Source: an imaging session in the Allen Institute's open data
# A thin sheet of visual cortex answers fast motion and leads a 4–6 Hz rhythm

A high-contrast pattern racing across the visual field might be expected to excite visual cortex. In this mouse it mostly did the opposite. Averaged over directions, fast gratings suppressed half of 2,850 neurons in the upper third of a millimetre of primary visual cortex (V1) and excited fewer than one in ten. The excited cells were concentrated in a sheet roughly 50 µm thick, about 250 µm below the surface, with suppressed tissue above and below.

The same sheet stood out in a second way. While the mouse sat still, gratings often set most of the population pulsing four to six times a second, and on average the sheet went first. The simplest reading is that the sheet is a main entry point for input from the thalamus. That is an inference: the thalamus was not recorded, and everything measured here comes from one hour in one animal.

## The circuit and the experiment

Signals from the retina reach V1 through the lateral geniculate nucleus of the thalamus. Its axons end most densely in layer 4 and the bottom of layer 3, where they contact both excitatory cells and the inhibitory cells that restrain them. Activity then spreads to the upper part of layer 2/3. Above that lies layer 1, whose few neurons are inhibitory. Along this path fast changes are filtered out: mouse V1 prefers slower drift than its thalamic input does (Camillo et al., 2020).

The mouse, a male aged 132 days, expressed the calcium indicator jGCaMP8s in excitatory and inhibitory neurons alike, so the two cannot be told apart. The indicator was tethered to ribosomes, which concentrates it in cell bodies. A two-photon microscope followed eight stacked planes, each 400 µm square, from 43 to 327 µm deep. Each cell was sampled 9.5 times a second. Because pairs of planes were scanned in turn, activity shared across depths could be followed 38 times a second. Activity is given as ΔF/F, the percentage change in a cell's fluorescence from its baseline.

The session belongs to a project on learning, but it involved no task or reward. Gratings drifted in one of eight directions for 2 s, with 1 s of grey between them. In mixed-contrast blocks they drifted at 1 Hz (cycles per second) with contrasts from 5 to 80%. In mixed-speed blocks the contrast stayed at 80% and the drift rate ranged from 1 to 15 Hz. The stripes always repeated every 25°, so faster motion also meant faster flicker. Each half of the session held a 14-minute mixed-contrast block followed by a mixed-speed block of the same length, with a six-minute break of grey between the halves. There were 1,092 gratings and 28 blank trials. The mouse moved its wheel only about 3% of the time, and the numbers below refer to stillness unless stated otherwise.

In the usual respects this was ordinary V1. Some 42% of neurons responded to their best grating in both halves of the session, and 62% of those preferred 1 or 2 Hz. Among cells driven by slow, strong gratings, 57% responded at least three times more to their preferred direction than to its opposite. Even at 5% contrast, the population identified the direction on 93% of held-out trials.

## Fast motion suppresses half the population

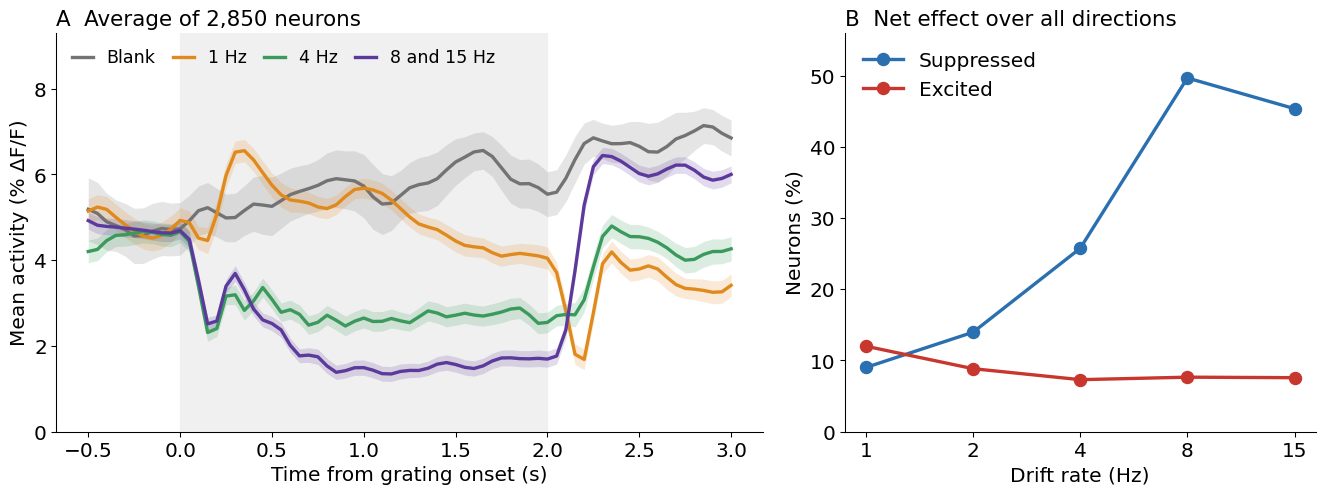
No contrast or drift rate lifted sustained population activity above its level on blank trials (panel A; the grey band marks the grating). At 1 Hz, the gains of a few tuned cells roughly offset small losses in many others. Faster drift broke this balance. Mean activity was 5.8% ΔF/F on blanks, 4.9% at 1 Hz, 2.7% at 4 Hz and 1.4% at 8 Hz. Firing inferred from the calcium signal fell to about 45% of its blank level at 8 and 15 Hz.

A neuron counts here as suppressed if its activity, averaged over directions, fell reliably below both blank trials and the moment before the grating. Excited means the reverse. The suppressed share grew from 9% at 1 Hz to 50% at 8 Hz (panel B). With 8 and 15 Hz taken together, 1,435 neurons were suppressed and 250 excited. Judged by their best direction alone, 13% were excited. Suppression began 80–100 ms after the grating appeared and lifted within about a quarter of a second of its end. The cells most active on a grey screen lost the most.

All eight directions had this effect, and individual cells behaved alike in two blocks half an hour apart (correlation 0.87). The suppressed cells fell as far, from a higher starting level, on the 13 fast trials when the mouse was moving. The exact reach of the suppression is less certain than its existence: about 60% of cells qualified under slightly different criteria, but only about a third when the glow of the surrounding tissue was subtracted in full, and a quarter to a third on inferred firing.

One likely mechanism is feedforward inhibition. Fast gratings could keep driving thalamic axons and the inhibitory cells they contact, at rates that most excitatory cells cannot follow. A withdrawal of background excitation would look the same, however. Nor were all inhibitory cells recruited. Of the 66 neurons in the sparse top plane, presumably layer 1 interneurons, 44% were suppressed and only three were excited.

## The cells excited by fast motion cluster in a thin sheet

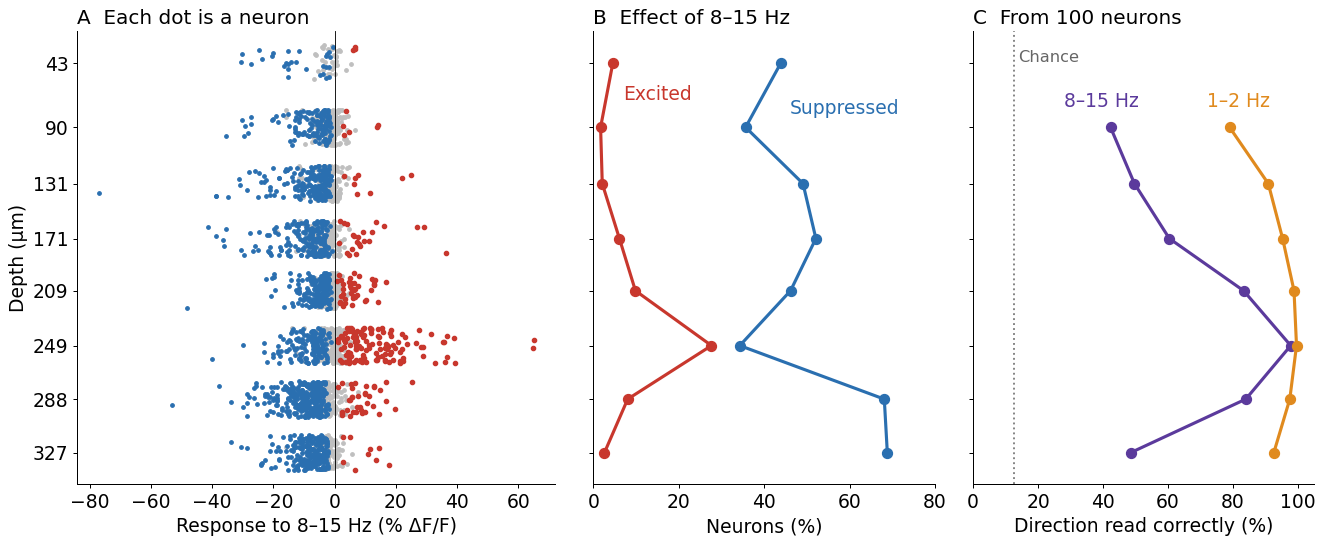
At 249 µm, fast gratings excited 28% of neurons. About 40 µm higher the share was 10%, and 40 µm lower it was 8%. It fell to 2% at 90–131 µm and to 3% at 327 µm (panels A and B). One plane thus held half of all the excited cells, although even there a third of the neurons were suppressed. Directly beneath it lay the most widely suppressed tissue in the column, where more than two thirds of neurons were turned down. The sheet's thickness at half height was about 50 µm, with an uncertainty of roughly 35–80 µm.

The excited cells were quick and selective. Their signal began to rise 40–60 ms after the grating appeared, before suppression took hold elsewhere, and stayed high for the full two seconds. Half of the responsive neurons at 249 µm preferred 8 or 15 Hz, against 5% at 90–131 µm. A hundred neurons drawn from the sheet's plane identified the direction of a fast grating on 98% of held-out trials, and a hundred from either neighbouring plane on about 84%. A hundred from 90 µm managed 42%, and a hundred from 327 µm managed 48% (panel C). Slow gratings could be read far better at both of those depths, at 79% and 93%.

The sheet is unlikely to be a quirk of one imaging plane. It appeared in both mixed-speed blocks, and its plane was no less noisy than the one at 131 µm, which was scanned at the same instant and was suppressed. It was also tilted by about 5°, passing into the neighbouring planes toward opposite sides of the field, as a real layer would. It was not devoted solely to speed, since it also held the largest share of cells driven by slow gratings: 50%, against 31–41% in the other densely populated planes.

Its depth and short delay suggest thalamic recipient cells near the border of layers 3 and 4. If so, much of the filtering of fast motion happens inside cortex, within about 100 µm of where the signal arrives. The surprise is the sharp lower edge, because thalamic input is usually pictured as a broad band. One guess is that a fast thalamic channel ends in a narrow tier of that band. No anatomical marker was available to place the layers.

## Gratings set off a rhythm whose pace depends on the stimulus

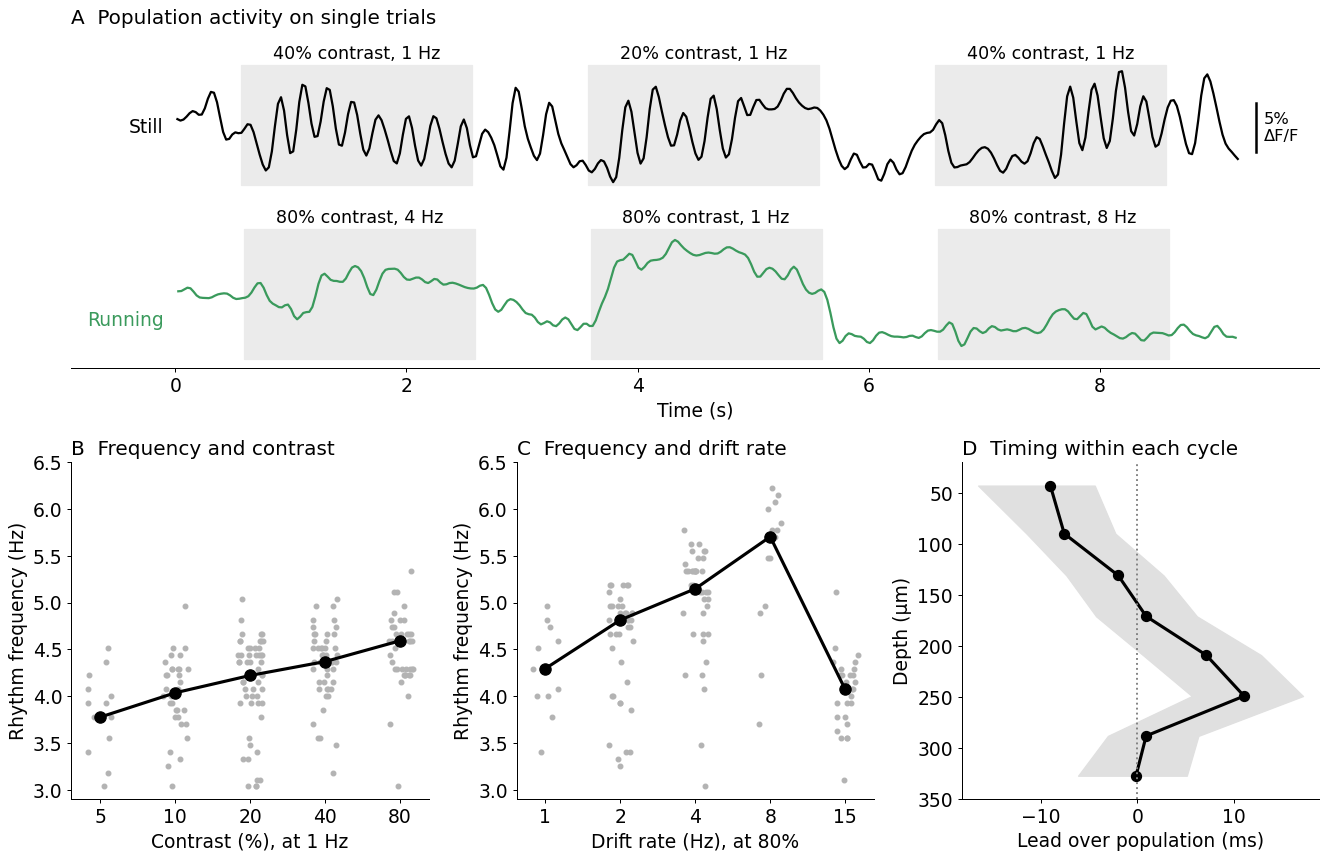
On single trials the population often broke into regular pulses (panel A shows selected examples). A trial counts as rhythmic when its 3.5–6.5 Hz power exceeded that of 95% of comparable stretches of grey screen. By that measure 31% of grating trials were rhythmic, and none of the 28 blanks. Sustained bouts, about three cycles or longer, numbered 356. They typically lasted a second and swung the population average by about 5% ΔF/F from trough to peak, as much as the whole suppression by fast motion. None occurred during the long grey period, when activity rolled more slowly, at 1–2 Hz. Moderate gratings were the best trigger: half of the trials at 20% contrast were rhythmic, against 14% at 5% contrast.

The rhythm did not copy the stimulus. After the first few beats its timing varied from trial to trial, so it nearly vanishes from averages. Yet the stimulus set its pace. The median frequency climbed steadily from 3.8 Hz at 5% contrast to 4.6 Hz at 80% (panel B). Drift at 2, 4 and 8 Hz pushed it to 4.8, 5.2 and 5.7 Hz, though only about one 8 Hz grating in six evoked it, and at 15 Hz it dropped back to 4.1 Hz (panel C). Both halves of the session showed these trends, and they remained when signals locked to the grating's own cycle were removed.

Electrode recordings have described a 3–6 Hz rhythm in V1 of immobile mice, strongest in layer 4 and proposed as a counterpart of the primate alpha rhythm (Senzai et al., 2019). It has been tied to the loop between thalamus and cortex (Nestvogel and McCormick, 2022), although recurrent cortical circuits can also produce such a rhythm in models (Gao et al., 2021). This session suggests an oscillator that speeds up with its input, perhaps because more strongly driven cells escape sooner from each wave of inhibition. The drop at 15 Hz would then reflect weaker thalamic drive. One result sits awkwardly with this: 15 Hz suppressed almost as many cells as 8 Hz did, so suppression and pace cannot both be simple readouts of the same drive.

## The beat tends to appear first in the sheet

The rhythm reached most cells. In 96% of neurons, activity was locked to the beat measured in the other planes, and none of these cells pulsed in opposition to the rest. About 80% remained locked when the surrounding glow was subtracted in full. But the depths were not quite simultaneous (panel D above). On average, calcium signals at 249 µm peaked about 10 ms ahead of the population as a whole. Cells at 90 µm followed them by 19 ms, those in layer 1 by 20 ms, and those below the sheet by 10–11 ms. The neurons excited by fast motion were earlier still, by a further 3–5 ms, even though the timing was measured during slower gratings. The sheet led the cells at 90 µm on about nine rhythmic trials in ten, and was the earliest of all eight planes on 40–50%.

Scanning order cannot explain this, because the sheet led the simultaneously scanned plane at 131 µm by 13 ms. A lead of 14–17 ms over the upper planes also remained among cells whose calcium signals faded at similar rates.

Brain movement or a shared background glow could make cells seem to pulse together. However, a neuron's pulses were 2.8 times larger when the grating moved in its preferred direction than when it moved at right angles, while the pulses in the surrounding tissue grew only 1.1 times. The rhythm therefore modulates each cell's own response. The order of events fits a volley that arrives in the sheet and spreads up and down from it, although calcium gives only an indirect measure of spike timing. Nothing below 327 µm was imaged, so an earlier source in the deep layers remains possible.

## The rhythm is absent during movement and costs little information

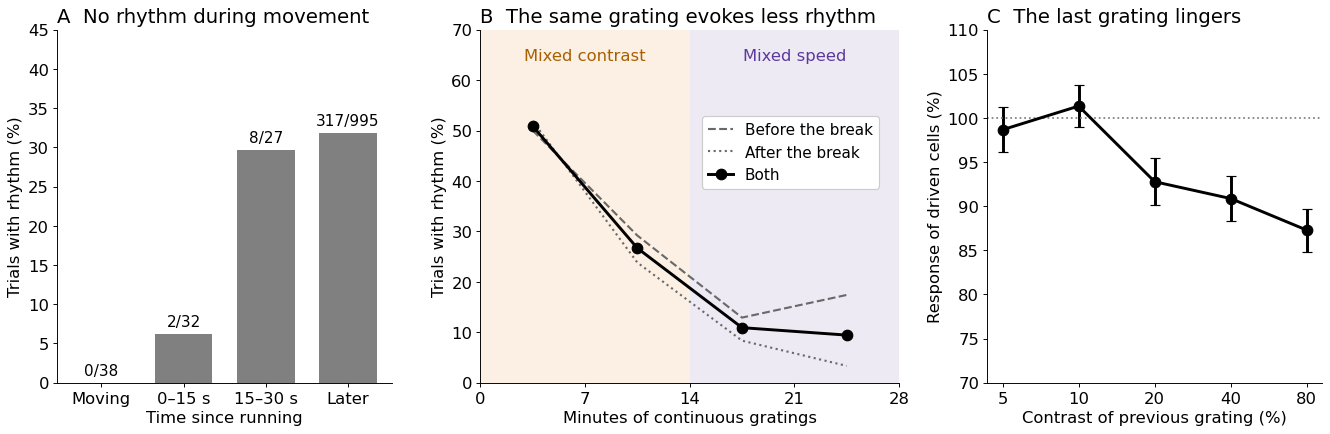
None of the 38 trials on which the mouse moved was rhythmic, where about ten would be expected from the same stimuli during stillness. The rhythm stayed scarce for 15 s after a run and was back to its usual rate within 30 s (panel A). During movement, cells responded about 45% more strongly to their preferred directions. Thirty of those trials fell within one four-minute stretch, so this rests on few independent episodes.

The lingering effect suggests that arousal, which outlasts a run, shifts the circuit out of its oscillating mode. No pupil or eye measurements were available to test this. Other work also urges caution, since a similar rhythm has been found at both high and low arousal (Einstein et al., 2017).

That study reported that the rhythm reduces visual responses, and here they were modestly weaker in its presence. For gratings of at least 10% contrast drifting at up to 4 Hz, responses to preferred directions were 12% smaller on rhythmic trials. Yet the population identified direction on at least 99% of trials with or without the rhythm, and groups of only 100 cells did no worse when it was present. At least for this easy distinction, the rhythm breaks the response into pulses and leaves its content intact.

## The rhythm wanes over minutes, and each grating leaves a trace

One stimulus, the 1 Hz grating at 80% contrast, appeared in both kinds of block. It evoked the rhythm on 51% of trials in the first seven minutes of gratings, and on 27%, 11% and 9% in the next three seven-minute spans (panel B above). After the grey break the rhythm was back in full and then waned again, which argues against a slow decline of the recording. Much of the fall came while the mix of stimuli was unchanged: across all gratings in mixed-contrast blocks, rhythmic trials dropped from 49% in the first half of a block to 29% in the second, while responses to preferred directions did not weaken. The switch to mixed speeds always came later, so any effect of its own cannot be separated from the passage of time. Gratings at 2 and 4 Hz still evoked the rhythm on about 40% of trials in those later blocks.

Slow adaptation to prolonged stimulation is a plausible cause, as is a change in alertness. Brief adaptation to contrast is not. Within mixed-contrast blocks, an 80% grating made the rhythm more likely on the next trial, at 47% against 33% after weaker gratings.

The previous grating also changed the size of responses. After a grating of 40–80% contrast, cells responded 12% less to their preferred direction than after one of 5–10% (panel C). Part of this was a lower starting point, since the rise from the moment before the grating shrank by only 5–10%. The loss was about as large when the earlier grating had a different orientation, so fatigue of the cells that had just fired is not enough to explain it.

The pause between gratings points the same way. After a slow grating, population activity stayed low, at 3.7% ΔF/F, against 6.8% after a blank and 5.0% during the long grey period. After a fast grating it sprang back to 6.1%, perhaps helped by a rebound from suppression. The depression after slow gratings extended to cells that no grating reliably drove, and even 5% contrast left activity at 4.7%. It is probably a property of the network, such as lingering inhibition or a loss of shared excitation.

## A small group prefers faint motion in one direction

Ninety-six neurons, 3.4% of the total, responded to faint gratings and reliably less to strong ones. About eight would be expected by chance. In their best direction they averaged 17% ΔF/F at 10% contrast, 10% at 40% contrast and only 1% at 80%. They made up 4–6% of cells between 90 and 209 µm and 1% at 327 µm. Their preferences were lopsided: 35 favoured the direction that runs from front to back, assuming the convention of earlier Allen Institute work, and seven favoured the opposite.

Millman et al. (2020) found this combination in VIP interneurons, which release other cells from inhibition, and more weakly in layer 2/3 pyramidal cells. The group here may include both. Their proposed circuit would explain it: VIP cells amplify weak input until, at higher contrast, somatostatin interneurons take over and shut them down. Front-to-back motion is what a mouse sees when it runs, but these cells showed the bias in an animal sitting still.

## What remains open

In this column, a difference of 80 µm in depth separated tissue that reported fast motion almost perfectly from tissue that was largely suppressed by it. Two different measurements, the response to fast gratings and the timing of an internally generated rhythm, picked out the same sheet. Whether its neurons form a distinct cell type, whether they receive a particular thalamic input, and whether other mice have the same sheet are questions this session cannot answer. Familiar stimuli are known to promote a 5 Hz rhythm in V1 (Gao et al., 2021), so its prominence here may also reflect this animal's past viewing, which a single session does not reveal.

